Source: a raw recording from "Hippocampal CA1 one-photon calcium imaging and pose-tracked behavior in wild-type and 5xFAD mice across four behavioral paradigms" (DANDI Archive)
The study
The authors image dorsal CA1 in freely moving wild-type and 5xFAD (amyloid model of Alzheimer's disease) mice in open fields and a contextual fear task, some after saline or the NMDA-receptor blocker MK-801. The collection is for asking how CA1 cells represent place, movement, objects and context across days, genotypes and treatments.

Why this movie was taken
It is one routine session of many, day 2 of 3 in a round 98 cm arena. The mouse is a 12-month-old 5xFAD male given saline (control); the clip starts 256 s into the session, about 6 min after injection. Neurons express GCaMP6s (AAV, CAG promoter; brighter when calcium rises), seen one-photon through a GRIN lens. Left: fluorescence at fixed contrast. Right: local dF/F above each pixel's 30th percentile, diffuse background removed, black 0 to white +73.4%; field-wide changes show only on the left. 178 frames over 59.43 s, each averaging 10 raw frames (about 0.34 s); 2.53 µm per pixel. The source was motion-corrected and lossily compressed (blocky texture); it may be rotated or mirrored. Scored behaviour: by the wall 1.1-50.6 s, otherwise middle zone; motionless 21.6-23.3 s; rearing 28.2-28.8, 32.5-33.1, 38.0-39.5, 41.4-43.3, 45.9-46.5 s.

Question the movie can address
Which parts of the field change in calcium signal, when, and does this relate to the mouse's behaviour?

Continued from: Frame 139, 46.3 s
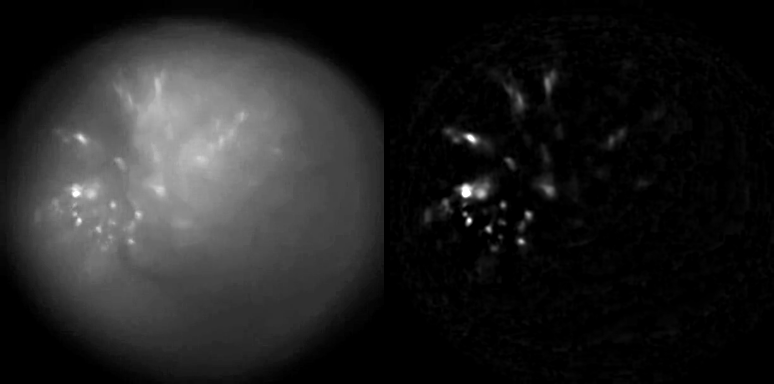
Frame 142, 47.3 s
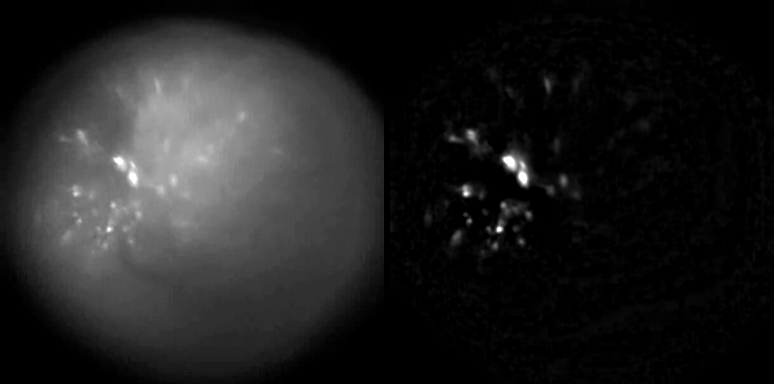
CA1 lets the far-side group wind down as the rear ends (46.5 s), then hands activity to a tight group beside the vessel. The spindle and the upper-field streaks dim steadily, as expected once firing slows and calcium is cleared. In the touching haloed pair, one member fades almost fully while the other lasts longer, which supports two separate cells.

By 47.0 s, one vessel-side cell brightens. Its neighbour, the chain's upper cell, is only faintly raised before and jumps to intense by 47.3 s, with a smaller source between them. The staggered timing favours separate neurons sharing input, and the steep second rise suggests a strong burst. A thin process appears to link the first cell to a dimming source nearby, though overlap is possible.

Among the far-side puncta, a soft arch appears and one spot intensifies as others fade, so they do not act as one unit. Far-side cells also gave way to other cells around 33 s, but those were compact cells at the vessel's bend and this vessel-side pair was silent then. So the same sequence has not repeated; position or internal drive could produce both handovers.

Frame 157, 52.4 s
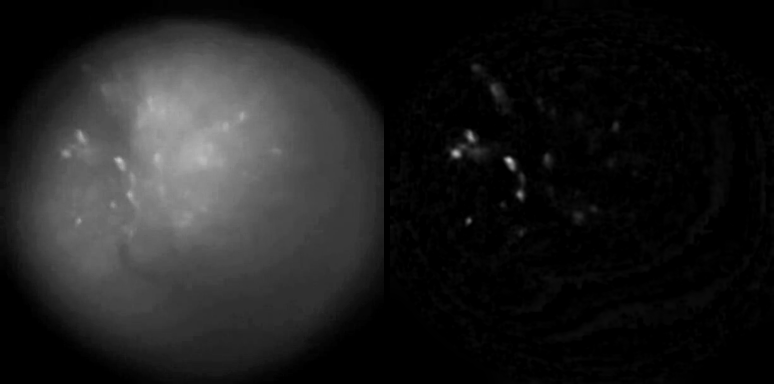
CA1 settles into a small, sustained ensemble beside the vessel, which winds down about a second after the mouse leaves the wall (50.6 s). Both cells of the intense pair and most far-side puncta dim by 48.3 s. By 49.0 s the chain's upper cell, one of the pair, bursts again while its partner fades, further evidence that they are separate neurons. The source across from it and a compact cell lower along the vessel brighten in the same interval. All three remain active through 50.7 s, probably through repeated firing, then weaken together from about 51.5 s, which suggests shared input or overlapping place fields. They ignited well before the mouse left the wall, so the zone change cannot have started them, though it could have ended them.

The raw central glow rises slightly to about 51.5 s, then falls below its earlier level by 52.4 s, so no broad recruitment of deeper cells or neuropil replaces them. The far-side spindle brightens at 51.7 s, then an adjacent cell by 52.4 s, again with no scored rear, so rearing is not required for that group.

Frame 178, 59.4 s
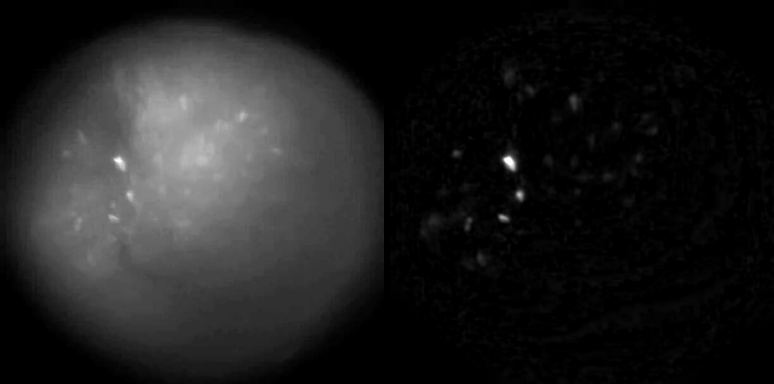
CA1 keeps the chain's cells active after the mouse leaves the wall, with a brief, scattered recruitment before a final strong burst. As the far-side spindle and its neighbour dim, the chain's upper cell is intense again by 53.1 s, after only a partial fade, alongside central sources and an upper-field streak that soon fade. At 54.7 s a straight segment joins the chain's two ends, then largely fades by 55.7 s while both ends persist. By 57.1 s a source offset to one side is bright instead, so this stretch probably holds separate cells or processes.

The upper cell then weakens as a vessel-bend cell, far-side spots and scattered central and upper-field sources light up by 57.1 s. The active area is only about half that of the broad recruitments at the wall. Most fade by 58.4 s, but the bend cell stays bright, probably through further firing. By 59.1 s the upper cell has gone from near baseline to intense again.

The chain was also strong at the wall, so neither zone alone explains its activity. The recruitment comes without a scored rear, so rearing is not required; position or internal drive remains possible.

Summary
Dorsal CA1 encodes experience through sparse bursts of pyramidal-cell firing. Each burst admits calcium, which GCaMP6s reports as a fast rise and a decay of a second or more. Here, small groups of cells took turns against a mostly quiet field. One cell, at the upper end of the vessel-side chain, dominated: it was intense from 2 s to about 10 s, again near 11 and 14-15 s, almost silent from 18 to 42 s, intense at 42-45 s, and active with short pauses from 47 s to the end, including in the middle zone. Its neighbours often changed independently, so the chain is probably several neurons, and their membership varied. Upper-field cells flared at 7.4-7.7 s, and a broad far-side patch at 21.2-21.5 s.

Wider recruitments spread across separated sites near 1, 7.7, 20.5, 24-26, 32.6, 39 and 46 s, usually with a raised raw glow, with weaker ones near 16 and 57 s. Most subsided within a few seconds. Shared excitation from CA3 or entorhinal cortex probably drove them, but inputs were not recorded.

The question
Partly. The movie shows clearly which regions changed and when: the vessel-side chain (7.7, 59.4 s), upper field (7.7 s), vessel bend and far side (21.5 s), and central field (20.5 s). It does not establish a behavioural link. The chain's upper cell was both intense and silent for long periods at the wall, and strong in the middle zone. Some cells remained active during the only stillness (22.8 s). Recruitment accompanied rears near 32.5, 38 and 45.9 s, but not 28.2 s, and followed only midway through the 41.4 s rear. Raw glow averaged about 2% higher during rears, but resolved activity was no more extensive. Glow also rose with running speed (rank correlation about 0.5), yet the link was strongest at the dim edge of the field, weak for resolved cells (about 0.2) and clearly repeated in only one of four other mice, so it may be partly optical. Without a position trace, place firing cannot be separated from internal drive.

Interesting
1. The chain's upper cell was intense for several seconds at a time, then nearly silent for 24 s. Place-field firing could explain this, as could amyloid-related hyperactivity or an interneuron (the CAG promoter is not restricted to pyramidal cells), though such long silence makes a tonically active interneuron less likely. The on-off pattern is clear; its cause is uncertain. Compare position-matched activity across sessions and wild-type littermates, then identify the cell histologically.

2. The far-side spindle burst near 1.3, 15.8, 32.6, 39, 46 and 51.7 s. Three bursts came at rears and three did not, a match that shifting the rears in time often equals. Near 1.3, 39 and 46 s it fired with the same bend cell and a touching far-side source, so a small ensemble may recur. Confidence is low; test it across sessions against time-shifted behaviour, with position as a covariate.

3. Far-side puncta sometimes brightened together, with thin links (14.1, 19.5 s), but diverged at 21.5 and 47.3 s. They may be small somata, or processes crossing the focal plane. Co-activation is fairly clear, identity is not. Test with source extraction on uncompressed data and two-photon imaging through the same lens.

